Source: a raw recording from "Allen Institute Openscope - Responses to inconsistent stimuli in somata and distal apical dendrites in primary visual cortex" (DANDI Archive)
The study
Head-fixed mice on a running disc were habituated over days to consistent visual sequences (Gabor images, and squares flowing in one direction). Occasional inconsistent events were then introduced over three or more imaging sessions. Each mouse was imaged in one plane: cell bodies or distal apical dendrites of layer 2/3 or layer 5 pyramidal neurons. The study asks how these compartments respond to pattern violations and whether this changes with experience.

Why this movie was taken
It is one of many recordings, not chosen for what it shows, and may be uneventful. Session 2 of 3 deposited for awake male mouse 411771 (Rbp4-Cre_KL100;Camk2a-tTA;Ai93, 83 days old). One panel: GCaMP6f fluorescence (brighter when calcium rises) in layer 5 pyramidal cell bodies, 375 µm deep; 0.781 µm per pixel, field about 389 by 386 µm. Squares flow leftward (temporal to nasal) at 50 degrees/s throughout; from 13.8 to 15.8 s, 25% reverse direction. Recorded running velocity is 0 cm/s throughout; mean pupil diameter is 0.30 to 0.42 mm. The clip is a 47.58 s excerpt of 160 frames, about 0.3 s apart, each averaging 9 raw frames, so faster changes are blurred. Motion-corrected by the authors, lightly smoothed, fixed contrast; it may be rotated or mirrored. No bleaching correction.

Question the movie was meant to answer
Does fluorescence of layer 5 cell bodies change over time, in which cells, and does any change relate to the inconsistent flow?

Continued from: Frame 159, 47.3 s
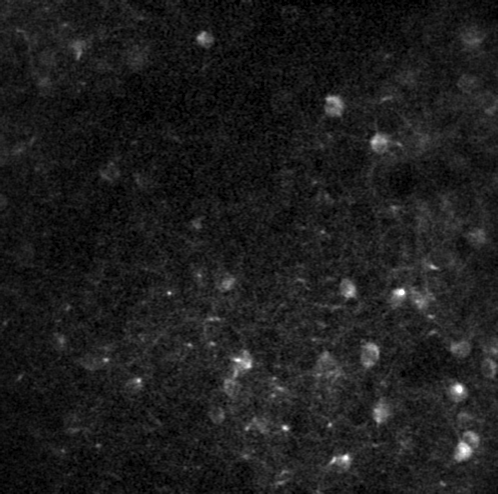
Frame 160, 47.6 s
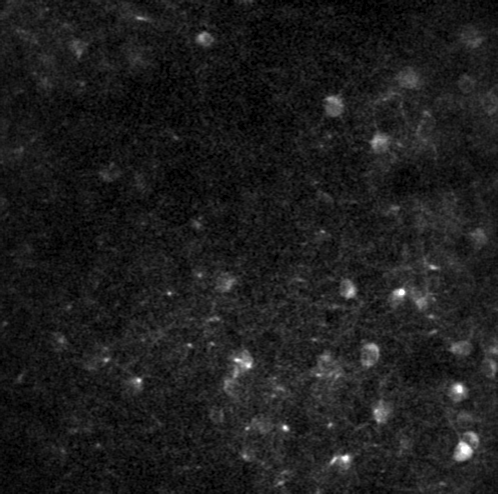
The two neurons that fired together continue to recover: the strongly active soma dims further and the vessel-side cell is almost back to its resting level with only faint stubs, as expected while calcium returns toward baseline. The strongly active soma also loses its dark centre and looks evenly filled. That could be cytoplasmic calcium falling toward the nuclear level, but a slightly different slice through the cell would look the same.

A blurred soma above the vessel-side neuron, barely visible at 47.3 s, becomes distinct at 47.6 s, and thin, broken processes appear below it. The same soma and the same branching processes lit up together at 38.0 s, so this is probably a second burst of a neuron lying slightly out of focus, which would account for its blur and the gaps in its dendrites. Axial movement need not explain it, although the vessel's edge softens and a few faint cells change outline in this frame. A short neurite also flashes at the far edge of the field, without a visible parent. Nothing here, 32 s after regular flow resumed, points to the reversal.

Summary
Layer 5 pyramidal neurons combine basal input with feedback to their apical tufts and send output to other areas. Calcium entering during spiking binds GCaMP6f, so brightening probably reports bursts. Through 47.6 s, single cells and small groups flared briefly while most somata held steady. An edge neuron fired at 0.9, 24.5 and 36.5 s, lighting the same dendrites each time. Arbors in the cluster flared at 1.5, 3.3, 4.5 and 6.3 s, a broad event followed at 6.9 s, and the vessel-side neuron fired at 13.2 s, just before the reversal. During the reversal, the upper cell of a touching pair rose to a peak at 15.0 s and a branched arbor flared at 15.6 s. Later that cell fired at 19.2, 28.1, 31.4, 39.2, 40.4 and 45.2 s, its partner at 38.3 and 44.9 s, a clustered cell at 39.2 and 41.3 s, and an isolated cell at 43.1 s. Two neurons about 45 µm apart brightened nearly together by 46.7 s, filling many dendrites. Thin dendrites usually faded before somata, consistent with faster calcium clearance. Because many neurites reappear in the same shape while steady somata keep their outlines, calcium entry explains most of these flashes; slight axial movement may still add to the faintest ones.

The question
Partly. Fluorescence clearly changes over time in individual somata, including the edge neuron, the vessel-side neuron, both cells of the touching pair and the pair of neurons at 46.7 s. A link to the inconsistent flow is not shown. The best candidate is the upper cell of the pair, which began to rise about half a second into the reversal, peaked at 15.0 s at about twice its resting signal and had shown only a weak earlier rise, at 3.0 s. Yet it fired at least six more comparable or larger bursts under regular flow. Small somata that brightened at 15.3 s did so again together at 21.5 s, and the arbor of 15.6 s returned at 33.2 s. The number of active structures during the reversal was close to the movie's average, and two other recordings of the same task, one from this mouse, show no overall rise either. One reversal and 0.3 s averaging cannot exclude a weak or cell-specific response.

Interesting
First, the touching neurons mostly burst in different frames, the upper at 15.0, 28.1 and 31.4 s without its partner, but they also fire within a second of each other near 38.3 to 39.2 s and 44.9 to 45.2 s. They may share some input while differing in tuning or projection class. I am fairly confident of the timing, because ring and dendrites identify which cell fires. Retrograde labelling, tuning measurements and paired recordings would test this.

Second, branched dendrites without an identifiable soma light up repeatedly in the same form: one arbor at 15.6 and 33.2 s, another at 22.1, 33.8 and 38.0 s. They are probably trunks and proximal branches of cells out of plane that burst repeatedly; local dendritic spikes remain possible, though in awake visual cortex only about 1.4% of layer 5 tuft events lacked a somatic event [PMC6974354]. Fast multi-plane imaging of sparsely labelled cells would separate these.

Third, several joint events occur under constant flow, at 6.9, 38.0, 41.3 and 46.7 s, with some of the same neurites taking part more than once. Shared input or brief arousal could recruit them; coactive groups recur in visual cortex both with and without stimulation, in layer 2/3 at least [PMC8376248]. The events are clear, their cause unknown. Longer recordings aligned to pupil and eye movements, compared with shuffled event times, would test it.

